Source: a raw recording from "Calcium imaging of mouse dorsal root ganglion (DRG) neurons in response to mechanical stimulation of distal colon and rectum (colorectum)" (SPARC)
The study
The authors image whole dorsal root ganglia (DRG) still connected to the colorectum, apply mechanical and chemical stimuli to the gut, and map where responding neurons lie across spinal levels.

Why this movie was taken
It is one of many recordings made to characterise colorectal afferents ganglion by ganglion; nobody selected it for its content. It shows the S1 DRG of mouse 20200930 (saline group), live ex vivo, widefield. VGLUT2 sensory neurons express GCaMP6f (brighter when calcium rises). The file name indicates graded colorectal distension, steps from 15 to 60 mmHg; onset times are not recorded. Only a small share of a ganglion's neurons serve the colon. Left: fluorescence, reduced in size. Right: same field, aligned, each spot's rise over baseline relative to its surroundings (black none, white 9%), lightly smoothed in space and time. The right panel hides field-wide changes; focus shifts, movement, debris or dust can light it up. 175 frames, one kept in 7 of 1225, so brief events may be missed. No time stamps (complete recordings in this series last about 30 to 35 s); scale not recorded.

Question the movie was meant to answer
Do any neurons in this ganglion change their calcium signal during colorectal distension, and if so which, where and when?

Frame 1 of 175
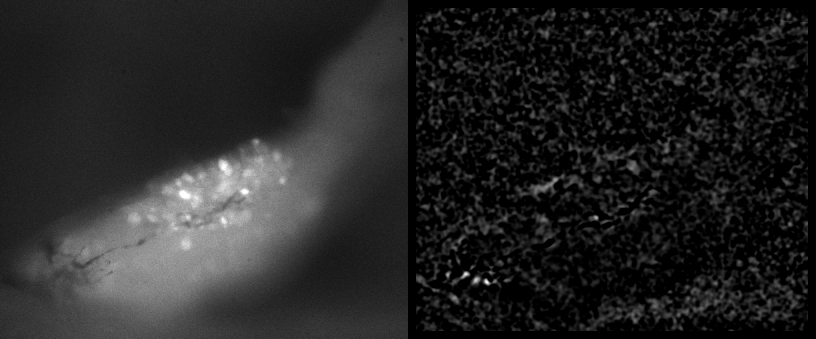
The S1 dorsal root ganglion houses the cell bodies of sensory neurons, each sending one axon branch to the periphery and another into the spinal cord. Here several dozen VGLUT2 neurons expressing GCaMP6f stand out as round somata clustered along one flank of the ganglion, while the paler tissue around them and the trunk leading away are probably axon bundles plus out-of-focus cells. The dark branching strands across the surface are probably blood vessels or pigmented cells.

Distension stretches the gut wall and opens mechanosensitive channels in colorectal endings. If those endings fire, spikes travelling up the pelvic afferents can invade the soma, open voltage-gated calcium channels and brighten GCaMP6f. Steps from 15 to 60 mmHg should separate low- from high-threshold afferents, but most S1 neurons serve other targets and should stay silent.

At the start, the ganglion shows no convincing response. The brightest somata may simply hold more indicator, have higher resting calcium or lie nearer focus, so brightness alone does not mean firing. The rise map is mostly noise. Its strongest spots follow the dark strands, as slight movement would produce, and a faint streak and patch among the somata are too weak to call activity.

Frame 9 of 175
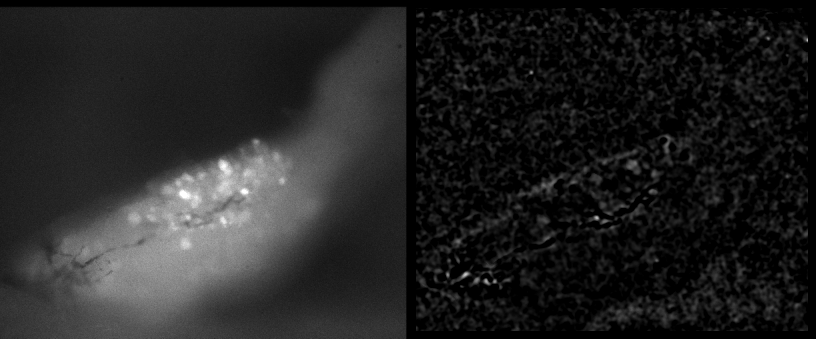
The ganglion starts to move near the end of this interval, probably because the first pressure step has begun, and none of its neurons yet shows a convincing calcium response. It lies still for over a second, then slides by about two-thirds of a soma's width within the last two kept frames. Another recording of this ganglion starts to move at the same point, so a programmed stimulus fits better than drift or handling. In this kind of preparation, distension is delivered as 5 s steps of 15, 30, 45 and 60 mmHg (PMC6513768). The move is therefore probably the onset of 15 mmHg, with the swelling gut pulling on the attached nerve.

The faint round patch overlies one of the brightest somata and was there before the movement, so it is not a response to the step. GCaMP6f usually rises within a few hundred milliseconds of a burst, so a discharge starting now would have had little time to show. The curved rim around somata at the cluster's far end, the exposed flank and the dark strands also carry signal. Calcium entry should fill a soma, so rims and edges fit movement or a focus change better.

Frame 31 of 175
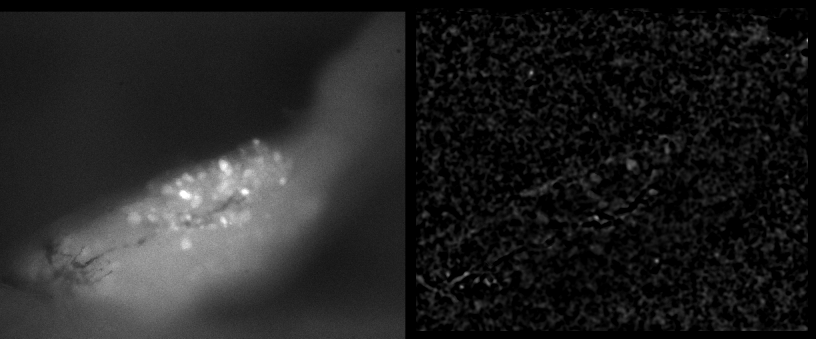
The ganglion is held about one soma's width from its resting position, probably throughout the 15 mmHg step, and no neuron switches on. For roughly another four seconds (estimated from typical recording lengths) it only creeps slightly further, as a nerve under steady load might. The bright somata hold their levels and no soma climbs and decays. If the displacement does report the step, low-threshold afferents should have been firing for seconds, so none in focus was strongly recruited.

The edge and rim signals weaken along the exposed flank and at the cluster's far end while the ganglion is displaced, supporting movement or focus as their cause. The round patch stays soma-sized and filled, with a fainter patch beside it, but its soma keeps its brightness relative to its neighbours to within about 1% of its resting value. It therefore gained nothing from the step; a slightly raised resting signal, slow bleaching or a small focus offset could each explain it. The small steady spot that appeared outside the ganglion with the shift is probably dust, not a neuron.

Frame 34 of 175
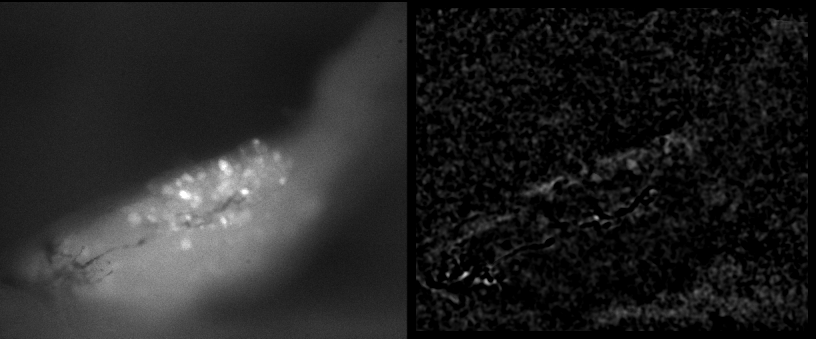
The ganglion springs back to its resting position, probably because the first pressure step has ended, and none of its neurons visibly switches on or off. The return covers most of a soma's width in one kept-frame step of about a fifth of a second (estimated from typical recording lengths), after a displacement that lasted roughly five seconds. That matches the length of a 5 s distension step (PMC6513768), so release of the gut's pull on the nerve explains it better than handling.

As the tissue returns, the rise map strengthens along the exposed flank, beside the dark strands and in the empty region beyond the opposite edge, the pattern it showed before the step. A signal that includes places without neurons fits position, focus or scattered light, not calcium entry. A neuron that had fired through the step should lose calcium gradually after release, and none does.

The round patch keeps its shape and strength through the return, so it belongs to the tissue, probably a soma, but it does not follow the pressure. The spot outside the ganglion vanishes with the shift, as dust fixed in the optics would.

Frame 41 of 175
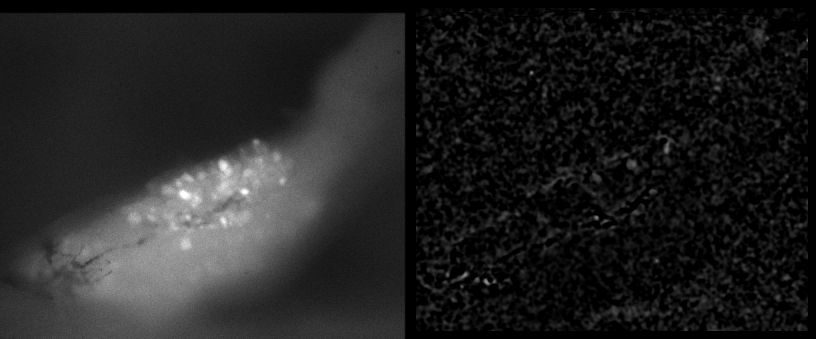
The ganglion rests between pressure steps for a little over a second (estimated from typical recording lengths), then jumps away again in the last kept-frame step, probably at the onset of the second step. None of its neurons visibly switches on in either phase. The new jump already exceeds the displacement of the first step, at about 1.3 soma widths, as expected if the next pressure is 30 mmHg and pulls harder on the nerve. High-threshold afferents should join the low-threshold ones at this pressure (PMC6513768), but their calcium would have had almost no time to rise.

The broad rises along the exposed flank and beyond the opposite edge persist while the tissue rests and fade as it is displaced, confirming that position or focus produces them. The small spot outside the tissue reappears with the jump, as dust fixed in the optics would whenever the ganglion moves beneath it.

The round patch in the cluster neither grows nor fades, so its neuron, if it is one, shows no response to the tug. The curved rim at the far end also persists, but still does not fill a soma.

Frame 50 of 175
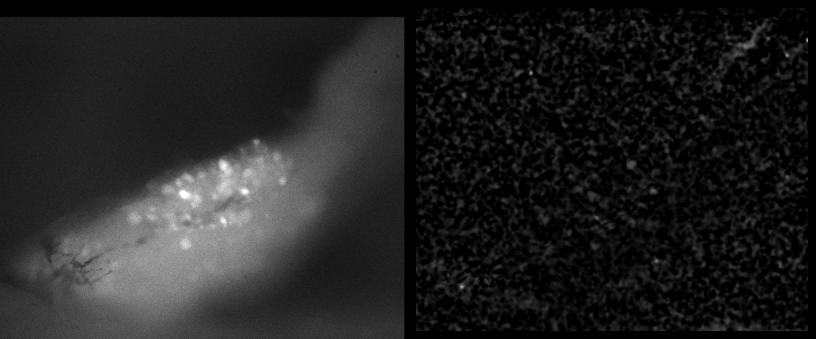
The ganglion settles into its second displaced position, about 1.7 soma widths from rest, and none of its neurons visibly switches on. Over about a second and a half (estimated from typical recording lengths), most of the extra movement comes in the first few kept frames and the tissue then holds nearly still, as expected early in a maintained pressure step. The rises along the dark strands, the exposed flank and the far-end rim fade with the displacement.

The round patch and a smaller one near it remain, and both overlie bright somata in the cluster. The round patch has weakened a little and neither climbs with the higher pressure, so they are not a response to distension.

The one newer feature is a streak on the nerve trunk, which appears as the ganglion is displaced and stays. Calcium in firing axons could in principle light a trunk, but this streak lies along its border and no soma joins it. A nerve bent or displaced by the pull is more likely.

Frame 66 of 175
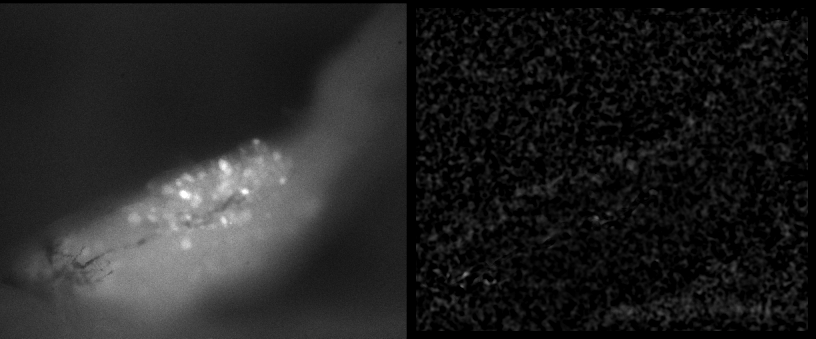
The ganglion is held in its second displaced position for nearly three seconds (estimated from typical recording lengths), then returns close to rest in the last half second, probably as the second pressure step ends. No neuron switches on in either phase. The displacement lasted about as long as the first one, so the rhythm now looks like a programmed series of distensions. With so little movement during the hold, a strong discharge in a focused soma should have been easy to see, yet none fills with new signal.

The streak on the nerve trunk disappears as the ganglion returns, which supports displacement over axonal calcium. Faint rises come back along the exposed flank and beyond the opposite edge, as they did after the first step.

The round patch persists, but its soma keeps nearly the same brightness relative to its neighbours whether the nerve is pulled or slack. The smaller patch fades and thins into lines beside the dark strand before the return, so slight movement explains it better than a second raised neuron.

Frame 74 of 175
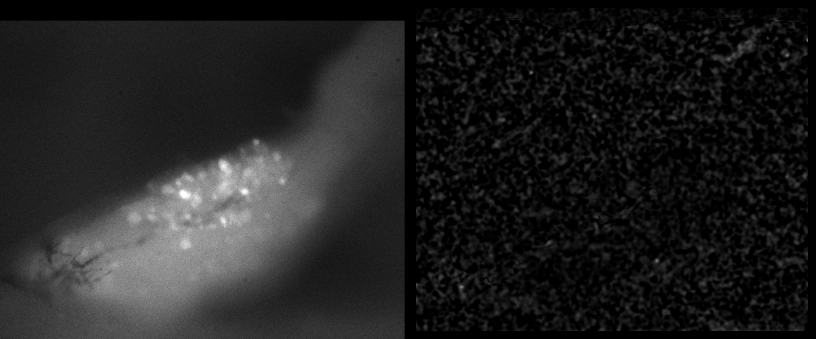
The ganglion rests for a little over a second (estimated from typical recording lengths), then jumps at the end by nearly two soma widths, further than at either earlier onset. The third pressure step has probably begun, and no neuron switches on during either phase. While the ganglion is at rest, rises strengthen together along the soma-rich flank, beside the dark strands and beyond the opposite edge. They start to fade just before the jump, probably because the map averages neighbouring frames, and are mostly gone after it. Calcium entry would not link neurons, vessel-like strands and empty space in this way, so position or tilt explains them better.

The streak on the nerve trunk returns with the jump, as expected if the nerve is pulled back toward its earlier displaced position, and no soma brightens with it. A pause of similar length before each of the last two jumps fits a programmed distension series better than gut contractions or handling.

The round patch brightens and then all but vanishes with these movement signals. That weakens the idea of a neuron held above baseline; a soma shifting slightly in focus is at least as likely.

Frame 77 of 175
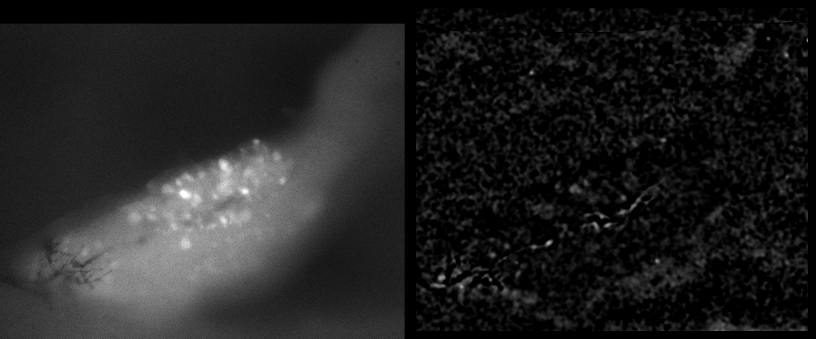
The ganglion completes its move into a third displaced position, about 2.4 soma widths from rest, in two small steps over roughly half a second (estimated from typical recording lengths). If the series ascends, this is probably 45 mmHg, and no neuron shows a convincing calcium response. Within the first step, thin rises appear almost at once along the dark strands, including a loop at one end, and then hold. They trace the strands' borders and do not fill neighbouring somata, as expected when dark vessels or pigmented cells shift and uncover brighter tissue. A broad, weak rise along the ganglion's opposite margin and a blurring of the nerve-trunk streak accompany them, so one change in position or tilt probably explains all three.

Faint soma-sized patches also appear in the cluster. The clearest fills a soma near the exposed flank that gains about 3% over its surroundings, which is what a weak afferent response might look like. However, in another recording of this ganglion at a different focal depth, the same soma loses about 3% in the matching phase. Calcium would raise it in both, so a focus change explains it better. A small spot at the cluster's trunkward tip appears with the second step and could have the same cause.

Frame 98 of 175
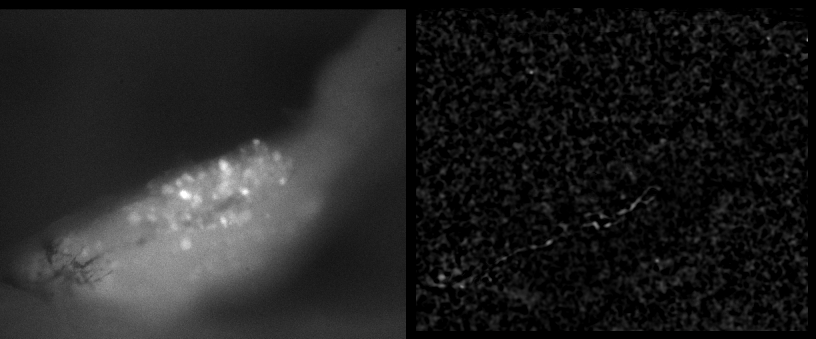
The ganglion holds its third displaced position for most of roughly four seconds (estimated from typical recording lengths), then swings back toward rest as the third pressure step probably ends. No neuron switches on in either phase. The still phase is a useful test of the response to what is probably 45 mmHg. Calcium in a firing soma would climb with the discharge and then decay, and a brief rise of about 5% in a detected soma should have stood out. Yet the patches in the cluster and the spot at its trunkward tip neither build nor decline beyond flicker. They fade toward the noise level as the tissue returns, so displacement explains them better than calcium entry.

The lines along the dark strands weaken but survive, because the return is still incomplete and the map averages neighbouring frames. A speck near the opposite margin appears whenever the ganglion is displaced and is probably dust on the optics, not a soma.

This step therefore recruited no strong response among the neurons in focus. A weak, steady plateau that begins and ends with the step would be harder to exclude, because focus changes on the same schedule.

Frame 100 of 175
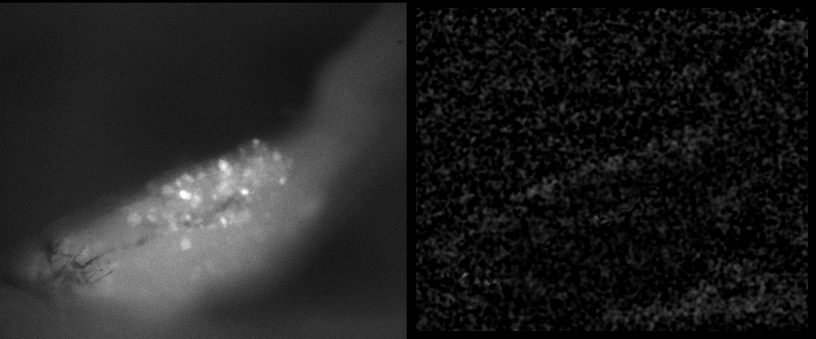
The ganglion finishes returning to its resting position within roughly a third of a second (estimated from typical recording lengths), probably because pressure has been released, and no neuron switches on. Most of the remaining movement comes in the first step, and the bright somata keep their relative brightness through it. None shows the slow fall in calcium that should follow a discharge sustained through the step.

The lines along the dark strands collapse on that step, while the strand between the ganglion's tapered end and the soma cluster looks darker and more continuous. The strand was probably partly out of focus while the ganglion was displaced and has now come back, which supports the earlier reading that those lines reflected position, not firing. The speck near the opposite margin fades too, as dust fixed in the optics would.

Weak, diffuse rises reappear along the soma-rich flank and beyond the opposite edge, where there are no somata, repeating the pattern of the earlier rest phases. None condenses into a filled soma.

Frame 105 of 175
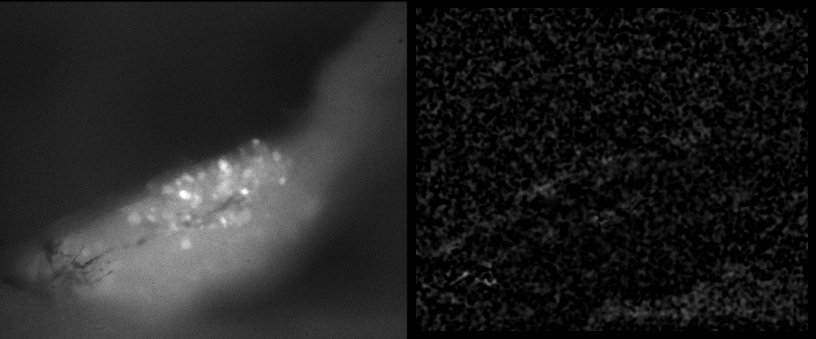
The ganglion rests for roughly a second (estimated from typical recording lengths), probably in the pause after the third pressure step, and no neuron shows a convincing calcium response. The bright somata keep their relative brightness. The dark strands look slightly crisper within the cluster, so the tissue is probably still settling in depth or tilt.

One soma beside the dark strand in the cluster gains a small, faint spot partway through, which is gone again by the end. A brief calcium transient could do this, but the spot barely exceeds the flicker. It also comes and goes as the rise along the soma-rich flank strengthens and weakens, so slight movement explains both better.

At the tapered end, short rises sharpen along the borders of the strands and persist. The weak rise beyond the opposite edge also remains, where there are no somata. Neither pattern indicates recruitment of neurons or late firing after the distension.

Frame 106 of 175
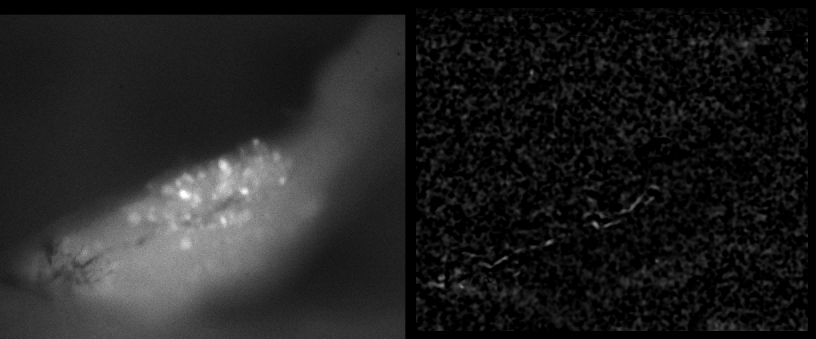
The ganglion starts its fourth jump within a single kept-frame step, about a fifth of a second (estimated from typical recording lengths), and no neuron switches on. It has moved about 1.3 soma widths and is probably caught mid-swing as the next pressure step begins. The pause before this jump matches the earlier pauses, and another recording of this ganglion starts moving at nearly the same point, so a programmed distension explains the timing better than gut contraction or handling.

The lines along the dark strands reappear all at once, running from near the tapered end into the soma cluster, while the strands themselves look softer. Probably the vessels or pigmented cells have shifted or tilted again, letting brighter tissue show where they lay. Calcium entry would fill round somata, and firing axons would not be expected to follow these strands so exactly.

The weak rises along the soma-rich flank and beyond the opposite edge fade on the same step, reversing the rest pattern. A neuron that responds to the new pressure would have had almost no time to show it.

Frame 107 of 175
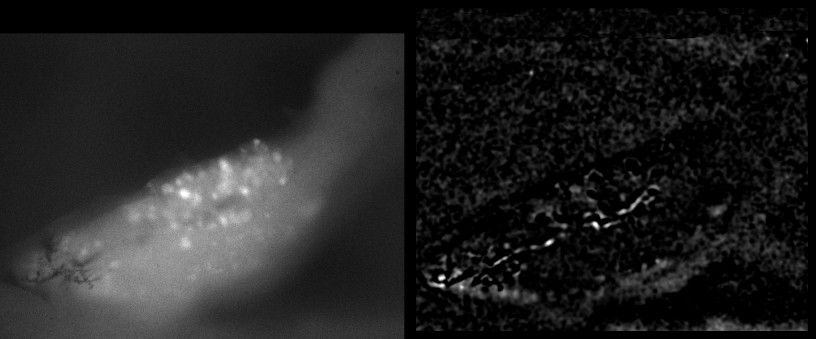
The ganglion lurches a further two soma widths in one kept-frame step (about a fifth of a second, estimated from typical recording lengths), reaching just over three soma widths from rest, and no neuron convincingly switches on. This is its largest displacement so far. The displacements have grown in order at successive jumps, as they should if 15, 30, 45 and now probably 60 mmHg pull progressively harder on the nerve. The ganglion probably tilts as well as slides: the dark strands at the tapered end sharpen and small somata toward the opposite margin become clearer, while the strand within the soma cluster softens.

The rises fit that tilt. Lines along the strands strengthen, thin rims outline somata without filling them, and a broad band lights the opposite margin while the soma-rich flank falls. Calcium entry would fill particular somata, not brighten one side of the ganglion against the other.

A compact patch also appears on the bulge of the opposite margin near the trunk. It looks larger and more diffuse than a focused soma and arrives with the lurch, so movement is likelier, though an out-of-focus neuron cannot be excluded.

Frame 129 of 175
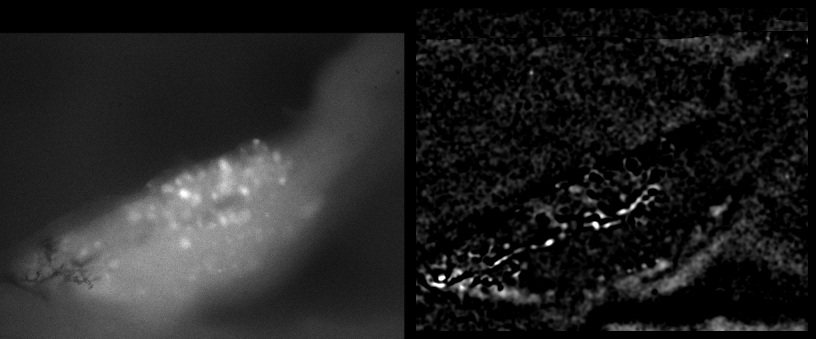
The ganglion holds its tilted position for roughly four seconds (estimated from typical recording lengths), probably through the 60 mmHg step, and no neuron switches on. Both low- and high-threshold colorectal afferents should respond at this pressure (PMC6513768), so this is the strongest test of the recording. A strong discharge in a focused soma should have stood out against the fixed pattern, yet no soma rises and decays on its own time course. Some somata brighten by a few percent relative to their surroundings and others dim by up to about 8%, all from the moment of the lurch, as expected when a tilt brings some into focus and takes others out.

The lines along the strands, the rims around somata and the band along the opposite margin strengthen together just after the lurch, then hold with little change. Part of that early growth is probably the map's time smoothing catching up with a sudden displacement. The patch on the bulge near the trunk follows the same course and gains a tail along the margin, so it looks more like a tilted edge than a round soma.

Sustained firing could also hold calcium on a plateau, so a weak steady response that starts and stops with the step cannot be separated from focus here.

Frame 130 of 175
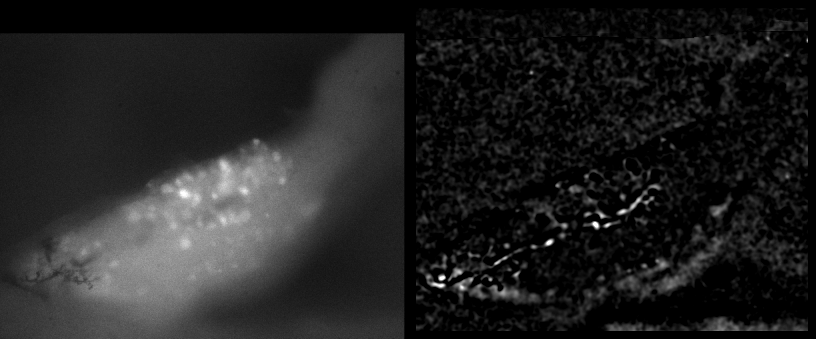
The ganglion stays where it was through this single kept-frame step, about a fifth of a second (estimated from typical recording lengths), and no neuron switches on. The bright somata keep their relative brightness, so the hold at what is probably 60 mmHg continues unchanged.

The band along the opposite margin, the patch on the bulge near the trunk and a faint rise on the trunk itself all dim a little together in the map. The underlying fluorescence of the band does not fall, and the map averages neighbouring frames, so this dimming is not an event in the tissue. A neuron recovering from firing would dim in the fluorescence itself and on its own time course. The lines along the strand within the cluster barely change.

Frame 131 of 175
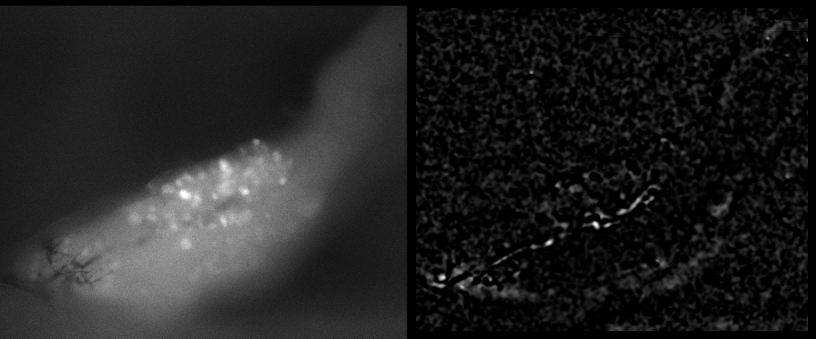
The ganglion swings back by nearly three soma widths within a single kept-frame step (about a fifth of a second, estimated from typical recording lengths), and no neuron switches on. This almost completely undoes the largest displacement, which lasted about as long as the earlier ones, so release of the fourth pressure step from the gut and nerve is the likeliest cause. The strands at the tapered end soften and spread, small somata toward the opposite margin blur again, and the brightest somata keep their relative brightness.

The band along the opposite margin, the patch on the bulge and the rims around somata fade together as the depressed soma-rich flank recovers. Their reversal with the tissue's return is strong evidence that tilt produced them, since calcium in a neuron would decay on its own schedule. The lines along the strands fade less, partly because the return is not quite complete and partly because the map's time smoothing leaves a remnant.

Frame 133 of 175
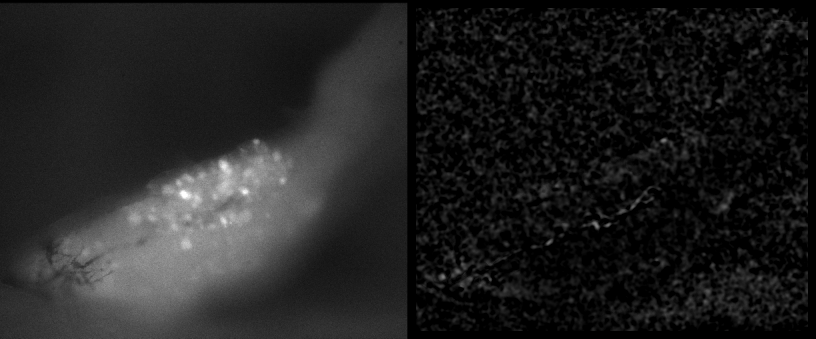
The ganglion settles after its swing back, and no neuron convincingly switches on. Over roughly a third of a second (estimated from typical recording lengths), it shifts only slightly further and the bright somata keep their relative brightness. A neuron driven hard through the last pressure step should still be losing calcium now, and none stands out. The band along the opposite margin disappears and the patch on the bulge shrinks to a faint remnant. The lines along the strands dim in step with both, as expected while the map's smoothing catches up. The strand lines within the cluster fade least, so a small residual offset remains possible.

Weak, diffuse rises now replace them along the soma-rich flank and beyond the opposite edge, where there are no somata, repeating the state seen in each earlier rest phase. The small spot over a soma at the cluster's trunkward tip stands out slightly within that flank rise. Because it returns with the position change, movement still explains it better than calcium entry, unless it keeps growing while the tissue is still.

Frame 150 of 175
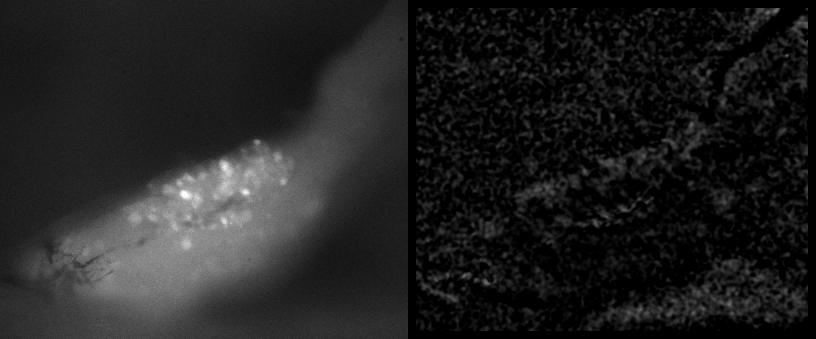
The ganglion lies near its resting position for most of roughly three seconds (estimated from typical recording lengths), then its nerve trunk starts to shift relative to the somata, and no neuron convincingly switches on. Four displacements have now come and gone, so the distension series is probably over and this is a recovery period. The spot at the cluster's trunkward tip fades instead of growing, along with the strand lines and the remnant on the bulge, so settling or map smoothing explains it better than sustained firing.

During this quieter phase, a weak elongated patch develops on the exposed flank near the cluster's end toward the taper and lasts over a second. Slow calcium entry in a deeper neuron is possible, but the same stretch of flank rises in every earlier rest phase, follows the margin and fills no distinct soma, so it belongs to the resting position.

By the end, the trunk border darkens beside a rising band, as expected if the nerve bends or slides sideways. The flank brightens broadly and the strand lines return. This shift is small and lies outside the rhythm of the pressure steps, so handling, or a late tug from the emptying gut, is more likely than a new step.

